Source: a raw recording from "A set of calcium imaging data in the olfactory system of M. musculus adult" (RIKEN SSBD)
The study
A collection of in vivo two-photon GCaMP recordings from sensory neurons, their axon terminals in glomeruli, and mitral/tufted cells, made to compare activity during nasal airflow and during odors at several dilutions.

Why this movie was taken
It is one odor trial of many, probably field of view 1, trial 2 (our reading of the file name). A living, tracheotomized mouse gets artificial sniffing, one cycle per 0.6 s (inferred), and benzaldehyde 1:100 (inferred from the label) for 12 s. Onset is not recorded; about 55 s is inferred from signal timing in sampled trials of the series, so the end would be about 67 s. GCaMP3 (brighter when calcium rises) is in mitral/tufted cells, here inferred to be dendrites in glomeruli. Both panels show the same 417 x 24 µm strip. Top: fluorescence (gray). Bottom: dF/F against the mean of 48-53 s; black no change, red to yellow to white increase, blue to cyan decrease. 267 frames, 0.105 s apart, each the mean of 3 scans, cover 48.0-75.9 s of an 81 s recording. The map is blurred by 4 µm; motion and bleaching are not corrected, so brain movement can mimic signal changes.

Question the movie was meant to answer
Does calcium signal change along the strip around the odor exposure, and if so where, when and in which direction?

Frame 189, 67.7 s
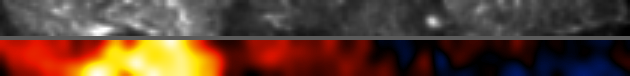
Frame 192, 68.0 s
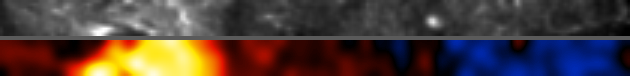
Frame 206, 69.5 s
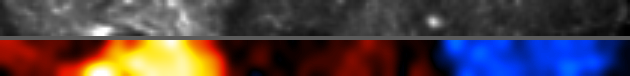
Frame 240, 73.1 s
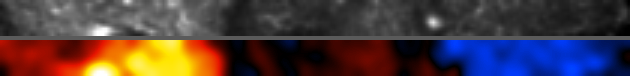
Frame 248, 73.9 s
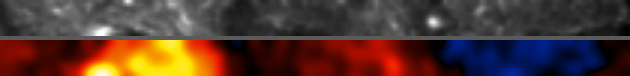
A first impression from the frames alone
A strongly excited tuft flips to a deep, rhythm-free undershoot filling nearly the same footprint. Seen: the tuft pulses strongly at every sniff until 67.2 s, reaches baseline at 67.7 s, and sinks to about 23% below it by 69.5 s. The deepest resting trough was about 10%. The decrease fills almost the area that had been excited and stops at the same border near the spot. The sniff ripple disappears, then returns weakly during the slow climb from about 72 s. Inference: part of the resting fluorescence here reflects tonic or airflow-driven calcium, which is switched off after the odor. Candidate causes are sensory neurons left unresponsive to airflow, presynaptic inhibition of their terminals, or a slow potassium conductance. A blood-flow change over the active glomerulus could also dim it for seconds, but would not by itself abolish the rhythm.

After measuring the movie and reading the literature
Glomerulus dims, falls silent, then restarts late
In all four trials from one field, a patch of mouse olfactory bulb strongly excited by 12 seconds of almond odor then dropped below its resting brightness and almost stopped following the artificial sniffs; the rhythm came back within about 5 seconds while the patch was still dim, but peaked about a quarter of a sniff later than before the odor.

The tests that would settle the cause cannot be run: there is no sensory-terminal imaging, calcium-insensitive reference, drug block or clean-air trial. What follows concerns one patch in four trials of one field.

The patch is driven hard by benzaldehyde and then dims below rest in 4 of 4 trials, by 17-30%. In the main movie it averages -23%, against a deepest resting trough of -10.5%. The fall is a smooth exponential of 0.45 s, and excited and depressed areas nearly coincide (Jaccard 0.91-0.97). Three other odor-excited regions do not clearly undershoot.

The sniff rhythm nearly stops in 4 of 4 trials. Relative to local brightness it falls to 14-40% of rest, so it is not merely scaled down. In three trials a residue exceeds noise. Region A keeps pulsing, although 2-28% smaller, so sniffing had not stopped.

Rhythm and mean then recover separately. Between 68.2-70.0 and 70.0-71.8 s the rhythm doubles or more while brightness hardly changes, in 4 of 4 trials. By 72-74 s it is roughly 70-98% of rest with the patch still 10-23% dim. Low indicator sensitivity is therefore unlikely to be the whole cause, although indicator lag weakens the test.

The returned rhythm peaks about 80-100 degrees late (135-170 ms) in 4 of 4 trials and every third of the patch; A and the gap show no comparable shift. Against specificity, region B also shifts. A sinusoid fit cannot separate delay from a changed waveform.

Could processing produce this? Three-scan averaging, blur and offset act equally before and after odor and cannot make a local loss or phase change; offset affects the percentage. Detrending on a rising signal could bias amplitude slightly. The excerpt ends at 75.9 s, before full recovery. Small motion exists (up to 0.65 px), but spot and gap do not dim appreciably.

The best explanation, inferred, is withdrawal of ongoing excitation that normally supports resting calcium, perhaps by adapted sensory input. Brighter-resting trials sink further to a shared level, but resting brightness falls with trial order, also in A, so bleaching or drift may contribute. Within the patch, more excited pixels sink deeper; across trials the weakest response sinks deepest. A potassium current and presynaptic inhibition therefore remain open.

Nearest opened paper: PMC8059884 attributes mitral/tufted suppression to lost glutamate drive. What may be new is the separate recovery and late phase; published adaptation delays reach only 15-24 ms. The likely source, Iwata et al. 2017, could not be opened and may show this.

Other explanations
1. Presynaptic or intraglomerular inhibition: fits confinement to one patch; inseparable from adapted input here; about 20% (included in the 65%).
2. Slow potassium conductance: about 15%. For: slow recovery and, within the patch, more excited pixels sink deeper (r -0.25 to -0.69). Against: across 4 trials, the weakest odor response (trial 1) has the deepest undershoot. The two comparisons disagree, so it stays open.
3. Lateral or centrifugal inhibition or another circuit effect: about 12%. Neighbour D brightens after odor as Far dims; causality untested.
4. Indicator insensitivity at low calcium: about 5% as sole cause. In 4 of 4 trials rhythm about doubles or more from 68.2-70.0 to 70.0-71.8 s with F nearly unchanged (0.69/0.71, 0.80/0.77, 0.79/0.79, 0.85/0.83). GCaMP lag on the falling side weakens this test, and a part contribution remains possible.
5. Blood, focus, motion, bleaching: about 3%. Fast fall, sharp border, near-constant spot and gap argue against; up to 0.65 px strip shift and spot centroid motion exist, and no reference channel can exclude it.
6. Sniffing stopped: disfavoured, as A pulses throughout; a modest change in airflow is not excluded because A's rhythm is 2-28% smaller and there is no airflow trace.
7. Neighbour bleed-through as the returned rhythm: disfavoured, since the gap phase differs; B, some 80 columns away, does share a late phase.

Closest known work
Nearest, PMC8059884 (passages opened): suppressive mitral/tufted calcium signals usually accompanied by glutamate below baseline, attributed to lost excitatory drive, possibly adapted sensory input. Same logic; it scored suppression from onset to 0.5 s after odor. Left as possibly new: post-excitation undershoot with rhythm loss, rhythm returning before the mean, and its late phase.
PMC13116878 (passages opened): basal glomerular calcium falls with nostril plugging, TTX or sensory ablation; supports the premise, no post-odor undershoot in passages read.
PMC4672005 (passages opened): adaptation delays mitral/tufted odor responses by 4 ms overall, 15-24 ms for sharp ones. Same direction, far smaller, and not clean-air rhythm after odor.
PMC4585128 (opened, search terms not found; abstract read): habituation after 30 s odor reflects reduced peripheral input; tests later odor responses.
PMC3610170, PMC7378796, PMC6397952, PMC5951802: passages opened, no matching result seen. PMC8474650 and PMC5719977: opened, search terms not found. PMC4463813, PMC8982644: abstracts only, mitral afterhyperpolarization.

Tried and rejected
Proportional shrinkage of rhythm with F: rejected, 4 of 4. Indicator insensitivity as sole cause: disfavoured, 4 of 4, with the indicator-lag caveat. Duplicate frames: none. Motion/focus: not supported but not excluded. Complete sniff stop: disfavoured by A. Simple scaling of undershoot with odor response: contradicted across trials, supported within the patch. D as a sniff monitor: dropped, since it loses rhythm in trials 1 and 3. Phase change unique to Far: rejected, B shifts too. A further literature search on post-odor phase was refused for quota, so the phase result is weakly searched.

